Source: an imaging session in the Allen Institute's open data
# Familiar pictures set how far running can drive VIP cells in visual cortex

VIP interneurons in mouse visual cortex are best known for becoming active when the animal runs. In this mouse, that depended on what was on the screen. Eight familiar photographs took turns, each flashing over and over. Under two of them, a long run drove the cells strongly, nearly as far as it did after a few minutes of blank grey screen. Under two others, similar running left them close to rest.

The session suggests a contest between a drive that comes with movement and a brake that comes with the pictures, each picture pressing with its own force. The cells' well-known response to a missing picture fits the same scheme, because it was large mainly when the mouse was already running. The evidence is nine cells in one animal on one day. The activity was measured; the drive and the brake are inferred.

## The circuit and the experiment

VIP cells, named for the vasoactive intestinal peptide they make, are inhibitory neurons concentrated in the upper layers of cortex. They inhibit somatostatin interneurons, which in turn inhibit excitatory pyramidal cells (Pfeffer et al., 2013). Active VIP cells can therefore raise the responsiveness of the local circuit, and locomotion is one thing that activates them (Fu et al., 2014). Somatostatin cells inhibit them in return. High-contrast gratings excite somatostatin cells and suppress many VIP cells (Millman et al., 2020).

The nine cells lay 175 µm deep, in layer 2/3 of the primary visual cortex of a five-month-old female. They expressed the calcium indicator GCaMP6f and were imaged 31 times a second for 75 minutes. Activity is given as ΔF/F, the rise in a cell's fluorescence over its resting level, so that 1.0 means a doubling. Population values are means of the nine cells, one of which supplied about a third of the activity in the task.

The mouse was head-fixed on a running disc. She saw five minutes of grey screen, an hour of the task, five more minutes of grey, and ten showings of a 30-second film. In the task a picture flashed for 250 ms every 750 ms, and licking when it changed earned water. Occasionally a flash was left out. She had seen these pictures in 20 earlier sessions and omissions in six.

She was impulsive. She started a bout of licking about every 3.5 seconds and cut short 986 of 1,072 trials by licking early. She responded to 58 of 71 real changes, but also to 8 of 10 sham changes, which suggests that she relied largely on timing. Early licks postponed the next change, so a picture typically kept repeating for 34 seconds. These long stretches, and her habit of alternating between running and rest, make it possible to separate the effect of a picture from the effect of movement.

## The task holds the cells down

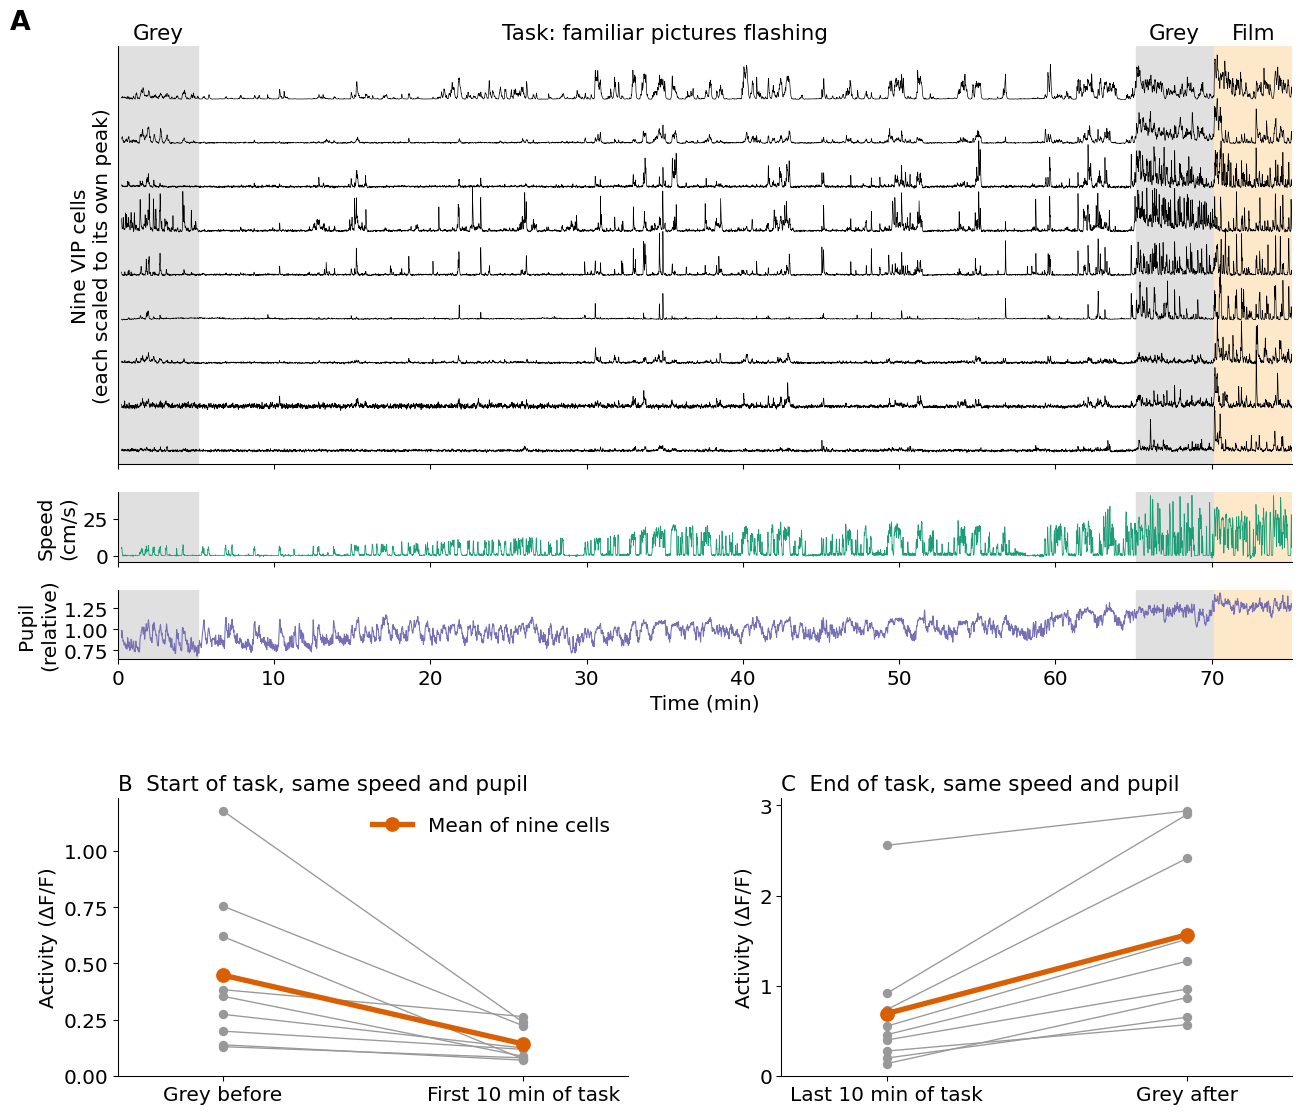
The cells were quietest during the task (panel A). The mouse also ran more and her pupil widened as the session went on, so the fair comparison is between nearby moments with the same speed and pupil size.

On those terms, population activity was 0.45 on the opening grey screen and 0.14 in the first ten minutes of the task, a ratio of about three (panel B). At the other end of the session, activity was 0.69 in the last ten minutes of the task and 1.57 on the grey screen that followed, a ratio of 2.3 with a 95% interval of 1.7 to 3.2 (panel C). All nine cells changed in the same direction at both transitions, seven or eight of them reliably. The most active cell gained little when the task ended.

Part of the release was a passing surge. Activity on the closing grey screen fell from 2.6 in the first minute to 1.0 in the fifth, as running also eased. In the last two minutes it was still nearly twice the matched task level.

A steady drift in focus cannot easily produce a step down at the start and a step up at the end. Licking does not explain the release either, since the ratio was still above two in seconds free of licks. The exact ratios depend on how resting fluorescence is defined, but their direction does not.

Suppression of VIP cells by familiar pictures is known from this task (Garrett et al., 2020). The likely route is that pictures excite pyramidal cells, which recruit somatostatin cells, which inhibit VIP cells. Those partners were not recorded here, and the flashes began and ended together with the chance of reward, so being in the task may contribute as well.

## Running recruits the cells over seconds

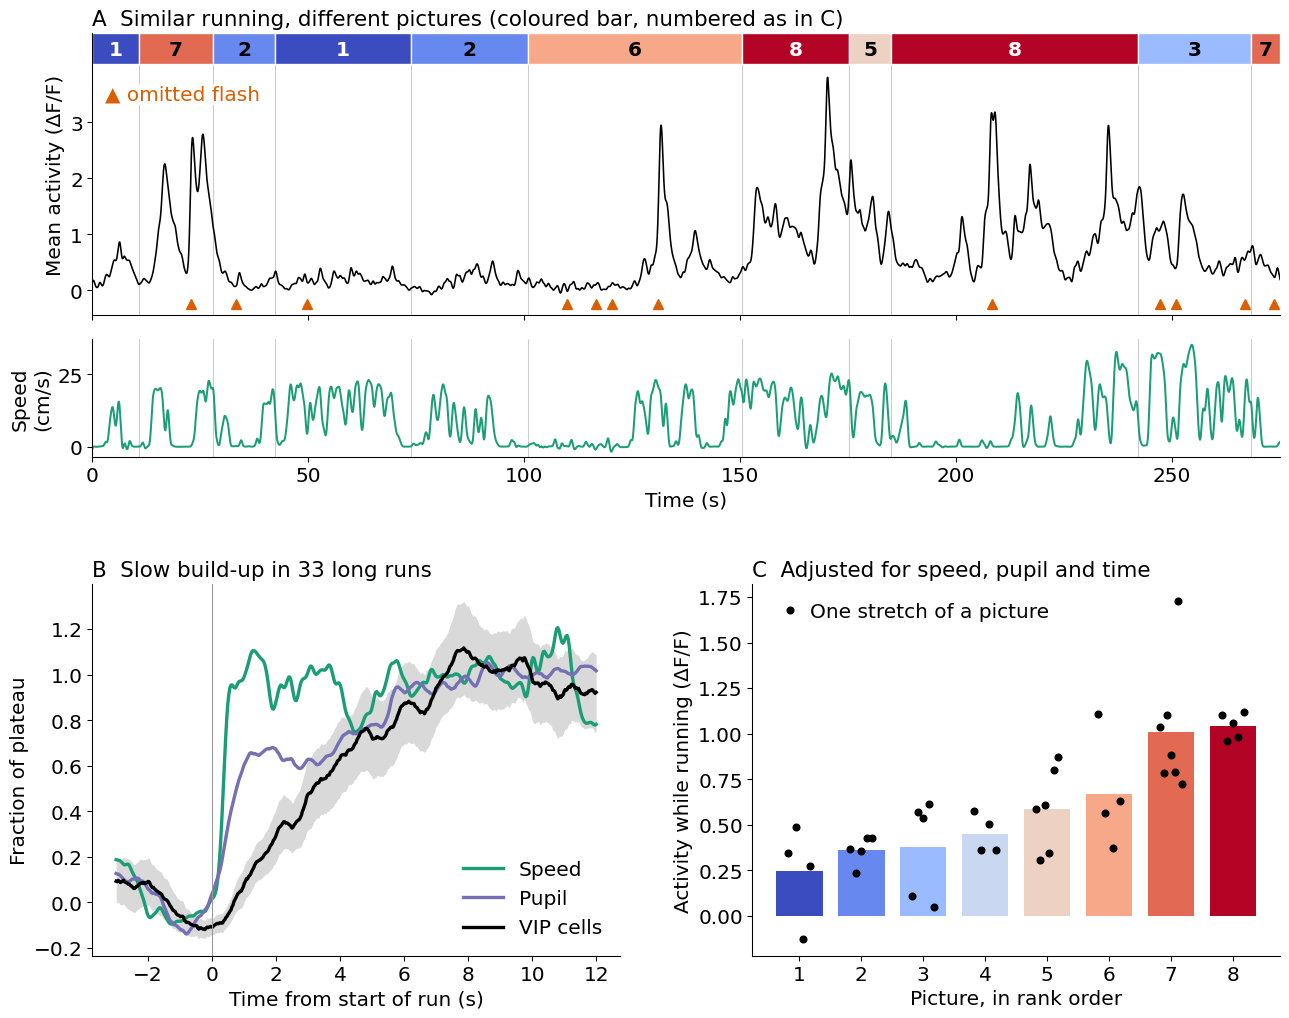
Within the task, population activity was 0.14 at rest and 0.69 during running, which filled 28% of the hour. The cells were slow to follow, however (panel B). In 33 runs lasting more than 12 seconds, speed reached half its plateau in 0.4 seconds and the pupil in 0.8 seconds. The VIP cells took 3.2 seconds, with an interval of 2.0 to 5.2, and went on climbing until about the eighth second. Eight of the nine cells rose in these runs. When the mouse stopped, activity fell halfway within about a second.

Brief runs of less than four seconds hardly engaged the cells, although they initially dilated the pupil as much as long runs did. Running averaged over the past few seconds predicted 42% of the variance in population activity in held-out parts of the task. Momentary speed predicted 30% and pupil size 22%, and the pupil added nothing once recent running was known. Brain motion and licking each predicted less than 10%. These cells followed sustained locomotion more closely than they followed the arousal visible in the pupil.

Acetylcholine is a likely source of the drive, since cholinergic axons in visual cortex signal whether a mouse is moving (Yogesh and Keller, 2024). One guess for the delay is that VIP cells must gradually overcome the cells that inhibit them. Calcium accumulation and the indicator's weak response to low firing rates could also stretch the rise, so 3.2 seconds may overstate the delay in spiking.

## Each picture sets its own limit

The most distinctive result is how differently the eight pictures treated a running mouse's VIP cells. In panel A of the figure above, about 25 seconds of running under picture 1 leaves the population almost flat. Similar running under picture 8 lifts it and keeps it up.

Forty separate stretches of a single picture contained sustained running (panel C). At equal speed, pupil size and time in the session, activity ranged from 0.25 under the most restrictive picture to 1.04 under the most permissive, a fourfold difference. Picture identity accounted for 64% of the remaining variation between stretches, against 18% when the labels were shuffled (p < 0.001). The pattern repeated between independent halves of the stretches, with a correlation of 0.76. Letting each picture scale the effect of running raised the held-out prediction from 42% to 53%. At rest, seven of the eight pictures held activity between 0.06 and 0.14, and only the most permissive stood out, at 0.30.

The effect was significant in six of the nine cells, and it survived leaving out the most active one. The cells broadly agreed but had preferences of their own. One reached about 2.5 under its favoured picture and stayed below 1 under every other.

At matched speed and pupil size, running brought activity to about 1.9 on the closing grey screen, 1.1 under the two most permissive pictures and 0.3 under the two most restrictive. Once the surge on grey had faded, the restrictive pair still held activity to a fifth of the grey level. The permissive pair allowed about four fifths, which was not reliably less than grey. The most active cell even exceeded its grey level under its favoured picture, so some pictures may excite as well as brake.

The difference between pictures was a sustained level. It was just as clear in the grey gaps between flashes. Five cells did ripple in time with the flashes during running, peaking either about 0.1 or about 0.35 seconds after onset, but the population ripple was only about 0.03. Slow calcium decay smooths such ripples, so spiking is probably more rhythmic than this.

Stray light from the monitor, which did reach the microscope, is not the cause. It was the same in every grey gap, and it shifted in opposite directions for the two most restrictive pictures. The mouse did run somewhat faster under some pictures than others, but the effect held after allowing for speed, gaze and licking.

A plausible mechanism is that each photograph puts a different amount of contrast on the part of the visual field that this patch of cortex serves, and so recruits a different amount of inhibition. That remains a guess, because neither the photographs nor the cells' receptive fields were available. If VIP cells disinhibit their neighbours as expected, the boost that running gives this patch would vary with the scene.

## A missing picture matters mainly during running

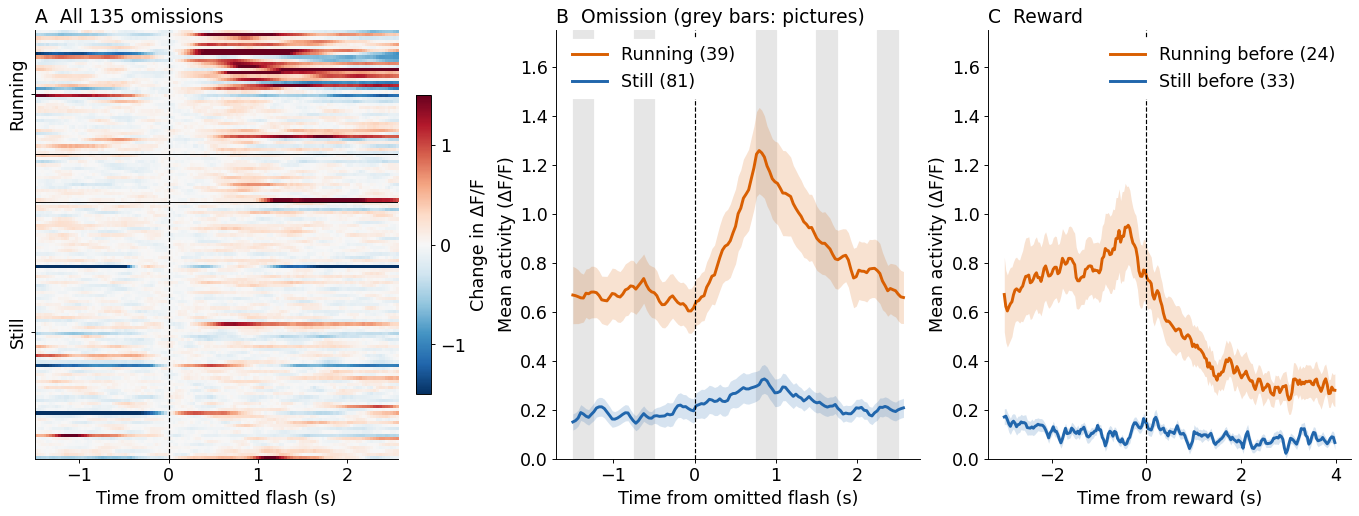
When a flash was omitted, activity started to climb about 0.1 seconds after the picture was due. It peaked at 0.8 seconds, just as the next picture arrived, and then fell (panel B). Six of the nine cells showed this clearly, and two supplied over half of the response. Such ramps are a standard result for VIP cells with familiar pictures (Garrett et al., 2020).

Here the average concealed a very uneven response (panel A). The rise was 0.50 for the 39 omissions that came during running and 0.08 for the 81 that came at rest (p < 0.001). The gap appeared in both halves of the session. A population burst, meaning a rise above 0.5, followed 13 of the 39 running omissions and 2 of the 81 resting ones. Ordinary flashes during running were followed by such a burst less than 5% of the time. Just 14 of all 135 omissions supplied 63% of the summed response. The bursts did not depend on the mouse speeding up or moving her eyes.

The population was thus a poor reporter of individual omissions, although the mouse was sensitive to them. At rest, when she had not licked for more than two seconds or so, she licked at 24 of 29 pictures that followed an omission, against 58% of ordinary repeats. Omissions influenced her behaviour in a state in which only one of these cells responded strongly, by about 0.4. The size of the VIP response did not reliably predict whether she licked.

The simplest reading is that an omission lets the brake lapse and exposes whatever drive is present. This agrees with electrical recordings in the same task, in which cortical firing ramps through an omission without a break at the expected moment (Nitzan and Buzsáki, 2025). Some observations are less tidy. The resting response was small but real, and relative to the preceding level it differed much less from the running response. Even during running, two thirds of omissions produced no burst. And because the flash interval never varied, this session cannot exclude a learned expectation of when the picture is due.

## Reward does not recruit the population

A change of picture produced a brief population rise of 0.09, against 0.02 for a repeat, and was clear in two cells. The water that followed added almost nothing (panel C above). When the mouse had been running, activity halved after reward, from 0.81 to 0.40, as she slowed from 14 to 3 cm/s to drink.

The 33 rewards earned at rest are the cleaner test. Her pupil dilated by 6%, yet population activity went from 0.10 to 0.08. No cell showed a lasting rise of more than about 0.05.

This contrasts with the cortex-wide activation of VIP cells by reward, visual cortex included, in mice learning an auditory task (Szadai et al., 2022). Reward signals may fade with long training, or the continuing flashes may hold them below threshold. The fall after running needs no special explanation beyond the loss of locomotor drive.

## Two cells burst after eye movements

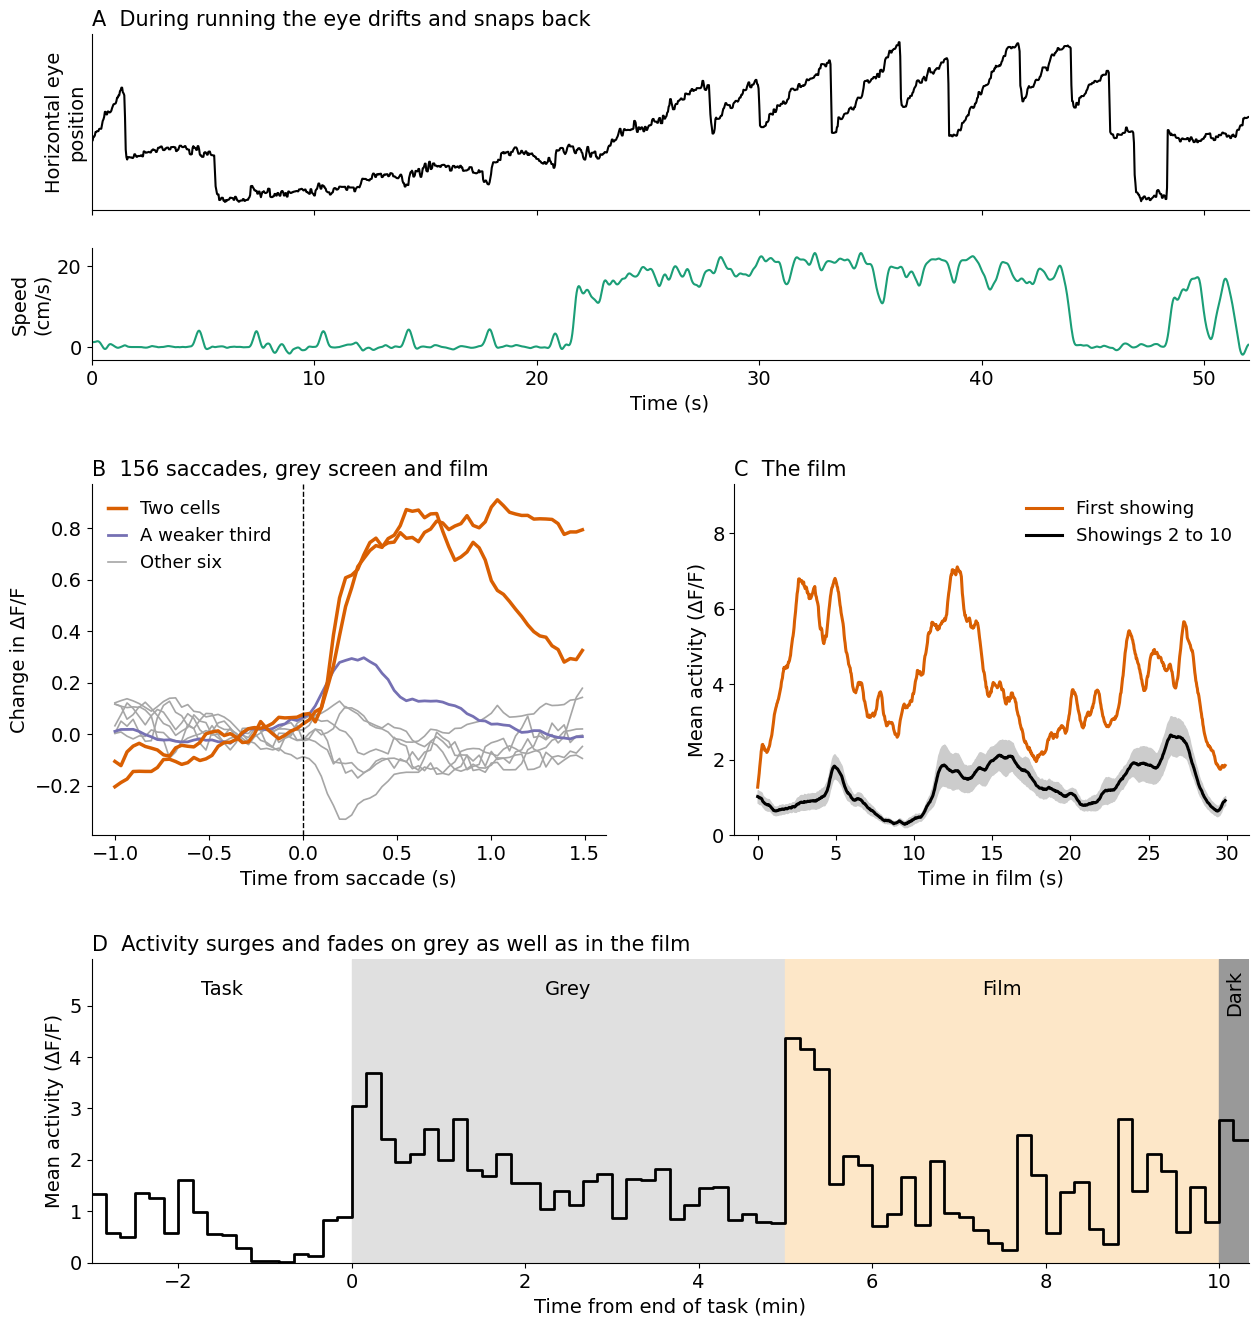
While the mouse ran, her eye drifted steadily in one direction and then snapped back, tracing a sawtooth (panel A). Of about 775 rapid eye movements, or saccades, 87% went the same way. In the task they came about 12 times a minute during running and 5 times a minute at rest. The drift continued on the grey screen, so the pictures did not cause it. It may be a reflex response to stepping on a rotating disc.

Two cells became active just after saccades (panel B). On the closing grey screen and during the film they rose by about 0.65, reaching half their peak in about 0.2 seconds. They were also the two with the largest omission responses. Their response appeared separately on grey, in the film and in the task, after allowing for running. In the task it was roughly a sixth of its size on grey, as expected if the pictures restrain this input too. A third cell rose by 0.22, less reliably. The brain shifted sideways by less than half a micrometre on average at these moments.

A response on a blank screen suggests a signal about the movement itself. Visual cortex receives such a signal from the pulvinar nucleus of the thalamus (Miura and Scanziani, 2022), which makes it a candidate here. But the two cells gave large bursts after only a fifth to a quarter of saccades, and the saccades tended to come as the mouse briefly slowed and set off again. The cells may be reporting a broader orienting movement, and the monitor's edges could supply some visual input.

## The film wakes even the quiet cells

Three faint cells did so little during the task that they could have been dismissed as unresponsive. During the film they reached peaks two to four times larger than anything they had produced in the task.

All nine cells followed the film's content to some degree, with correlations between showings of 0.13 to 0.44, each above chance. Running and pupil size did not account for this, and different cells peaked at different scenes.

Every cell was most active during the first showing (panel C). Population activity averaged 4.0 then and 1.2 over the next nine showings. The mouse ran faster at first and her pupil was 6% wider, but during fast running alone the difference was still 3.9 against 1.5. At matched running, the later showings gave no more activity than the last two minutes of grey.

Such surges did not need the film (panel D). Activity averaged 3.0 in the half minute after the flashes stopped, and jumped from 1.0 to 2.6 when the film ended and the screen darkened. The cells may be responding to the abrupt end of a long-standing scene. Each of these events happened once, and surprise cannot be separated from arousal.

## What this adds up to

In this mouse, a VIP cell's activity depended jointly on how long the animal had been running and on which picture she was seeing. Omissions and saccades added fast bursts in some cells, and reward added next to nothing. No new pictures were shown, so the session cannot say whether the brake depends on familiarity, although in other mice novel pictures excite VIP cells (Garrett et al., 2020).

The proposed mechanism makes a testable prediction. Somatostatin cells in the same patch should rank the eight pictures in the opposite order, and silencing them should let running drive the VIP cells about equally under all eight.

